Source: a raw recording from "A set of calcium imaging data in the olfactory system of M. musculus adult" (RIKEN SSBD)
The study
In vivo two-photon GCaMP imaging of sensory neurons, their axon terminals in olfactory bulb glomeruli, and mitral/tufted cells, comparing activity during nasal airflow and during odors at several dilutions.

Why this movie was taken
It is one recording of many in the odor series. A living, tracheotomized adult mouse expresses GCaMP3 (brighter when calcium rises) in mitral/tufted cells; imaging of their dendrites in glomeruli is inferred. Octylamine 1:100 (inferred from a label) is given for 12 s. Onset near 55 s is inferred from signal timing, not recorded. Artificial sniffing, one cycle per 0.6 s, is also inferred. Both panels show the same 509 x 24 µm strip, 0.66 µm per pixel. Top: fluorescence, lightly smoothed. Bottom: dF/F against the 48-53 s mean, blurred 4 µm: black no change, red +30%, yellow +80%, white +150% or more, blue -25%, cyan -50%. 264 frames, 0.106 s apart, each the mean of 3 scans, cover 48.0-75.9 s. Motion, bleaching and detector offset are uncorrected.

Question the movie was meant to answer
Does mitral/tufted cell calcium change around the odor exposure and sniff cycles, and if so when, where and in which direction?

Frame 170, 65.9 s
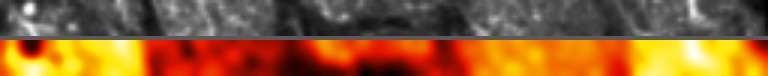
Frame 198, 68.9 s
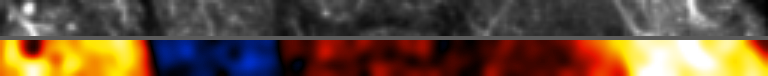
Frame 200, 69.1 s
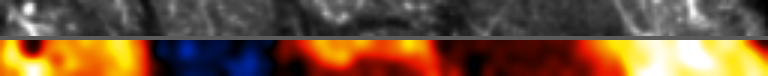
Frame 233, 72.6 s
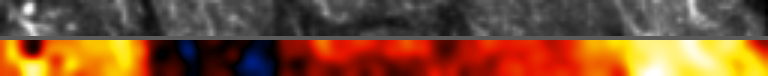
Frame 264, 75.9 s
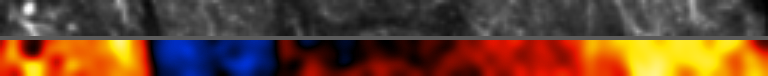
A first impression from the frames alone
Collapse at odor end, a pause of two to three sniffs, then a train of sniff-locked rebound responses. Seen: after a last large peak near 67.4 s the tufts fall to about 9% by 68.3 s, give a small rise at 68.7 s, then 56% at 69.1 s and 104% at 69.9 s, decreasing on each later sniff until about 74 s. The rebound exceeds the late-odor sniff average (about 46-60%). Simple odor washout should give a monotonic fall. Inference: sensory neurons or their terminals may have been driven too hard (depolarization block, adaptation or presynaptic inhibition) and respond again as concentration falls through their working range; the pause itself remains unexplained. Release from bulb inhibition is an alternative.

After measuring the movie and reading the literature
After odor stops, one glomerulus pauses, then rebounds
In all four recordings of one field in the mouse olfactory bulb, at the inferred end of a 12-second odor, one strongly responding patch dimmed for about two sniffs and then brightened again in step with the sniffs for about five seconds; why it does so is untested.

What could not be tested comes first. No odor or sniff trace exists, and no sensory-terminal, lower-dilution, blank or other-odor movie was available. The cause is therefore untested, and the claim covers one glomerulus of five measured, in one field, with one odor and dilution.

Within that limit the observation is solid: it is present in 4 of 4 trials. In the main movie, calcium still peaks at 154% at 67.4 s, falls to 19% by 68.4 s, gives one small response (43%), restarts abruptly at 69.0 s, climbs to 208% and then shrinks sniff by sniff to near baseline at about 75 s. Across the four trials the minima are 14-27% and the mean rebound is 1.4-1.5 times the late-odor level. Rebound peaks keep the earlier sniff timing, so the clock was not reset. The gap is about two sniffs.

Could data handling create it? The frames average three scans (0.106 s) and the strip is lightly smoothed; neither can make a pause lasting over a second confined to one glomerulus. There are no duplicate frames, no saturated pixels in this glomerulus at 67-74 s and no relevant shift. The narrow strip samples one slice, and the excerpt ends at 75.9 s, after the response has ended.

The pause begins as the whole strip changes, 11.9-12.1 s after the first suppression in every trial, so it is very probably odor offset. The restart is large only in this glomerulus (70-105%), but the second glomerulus also rises slightly (4.7-9.7%) in 4 of 4. A repeated delivery artefact is therefore unlikely, not excluded.

The reader's overdriven-neuron idea predicts a rebound but not the pause. My best guess (35%) is adapted input falling silent when concentration drops, then recovering before residual odor clears. Bulb inhibition is close behind (30%): another glomerulus surges at offset, and the fall in the pause (2.2-2.4 per s) is slightly faster than any in odor (1.8-2.1) in 4 of 4. That surge persists through the rebound, so it cannot be the only brake. Response lag does not decide: it lengthens against one neighbor and shortens against another.

The nearest paper I opened, PMC4219419, already reports occasional mitral off-responses; decrement coding (PMC6397952) and non-monotonic output (PMC11908152) are also known. What remains is the pause followed by a sniff-locked train. The source paper was not available and may plot it, since the file is labelled Fig5-S5.

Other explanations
1. Bulb inhibition, then release or fading (about 30%). For: at offset E rises (205-289 to 300-405%) while B and D fall with C, 4 of 4; C falls slightly faster in the pause than in odor, 4 of 4; non-monotonic M/T output through interglomerular inhibition is reported (PMC11908152). Against: E is still 295-395% during the rebound in 4 of 4, so E alone cannot be a constant brake; C never goes below baseline.
2. Second odor pulse, purge or flow change (about 18%). For: no stimulus trace; a fixed rig event would repeat in every trial, so 4 of 4 does not exclude it. Small steps at rebound onset also occur elsewhere: B +4.7 to +9.7% in 4 of 4 (1.4-2.7 null SD), A about +10% in 2 of 4 (1.9-2.4 SD). Against: all are far below C's 70-105%, D and E show no consistent step, and sniff phase is unbroken.
3. Depolarization block or saturation relieved as concentration falls, the reader's main idea (about 10%). For: rebound exceeds late-odor level, 4 of 4. Against: a single-peaked concentration curve entered from above predicts a direct rise, not a pause, and sniff-locked responses persist in odor. Not directly tested.
4. Intrinsic post-inhibitory rebound or persistent feedback (about 6%). Against: a multi-cycle, sniff-locked train.
5. Motion, bleaching, averaging, display or splicing artefact (under 1%): checks.

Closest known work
Nearest opened: PMC4219419 (passages): mouse mitral cells occasionally show off-responses (citing Davison and Katz 2007; Kato 2012), none in almost 1000 tufted cell-odor pairs. Same: M/T calcium, off-type excitation. Left as new, as far as found: an already excited glomerulus pauses about two sniffs, then gives a sniff-locked train, in 4 of 4 trials of one field.
PMC11908152 (opened): nearly half of M/T glomeruli rise then fall with concentration, attributed to inhibition. Differs: responses measured during separate presentations at different concentrations; offset and rebound terms had no match.
PMC6397952 (opened): some M/T cells signal concentration decrements on a single-sniff scale. Differs: concentration steps, not a pause and rebound.
PMC3578271 (opened): juxtaglomerular OFF cells; different cell type.
PMC8059884 (opened): glutamate input and M/T calcium highly correlated; some responses return slowly after offset. No pause-rebound in the passages read.
PMC3610170 (opened): apparent offset responses from sniff bursts in awake mice; here the sniff period is fixed.
PMC9925048 (opened): locust receptor-neuron offset responses come immediately after inhibition, unlike this delayed rebound after excitation.
PMC4672005 (opened): adaptation versus dilution effects on M/T latency; cites Lecoq 2009 for strong peripheral adaptation at high concentration.
Only passages around search words were read, not whole papers.

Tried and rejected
- A check stopped with a code error after the main movie; the threshold test was rerun safely in a check and the sniff fits were repeated in all four movies in a check.
- C's lag as evidence of weaker drive: downgraded, because lag to D grows but lag to B shrinks at rebound, 4 of 4.
- Simple input reconstruction: for assumed indicator decay of 0.4, 0.6 or 0.8 s the rebound exceeds late odor and the gap is low in 4 of 4, but the gap estimate changes with the assumed decay (main 58, 19, -1), so it cannot tell missing input from inhibition.
- Sub-baseline suppression in C: not found in the full ROI (14-27%); sub-regions reach 4-43%. Residual indicator signal could hide it.
- Shared step at rebound onset: nothing comparable to C, though B rises a little in 4 of 4. The strip right of C steps 6.9-19.8%, read as spill-over.
- E as sole constant suppressor: rejected, E stays high in 4 of 4.
- Ten literature searches returned neither the source paper nor a pause-then-rebound report.

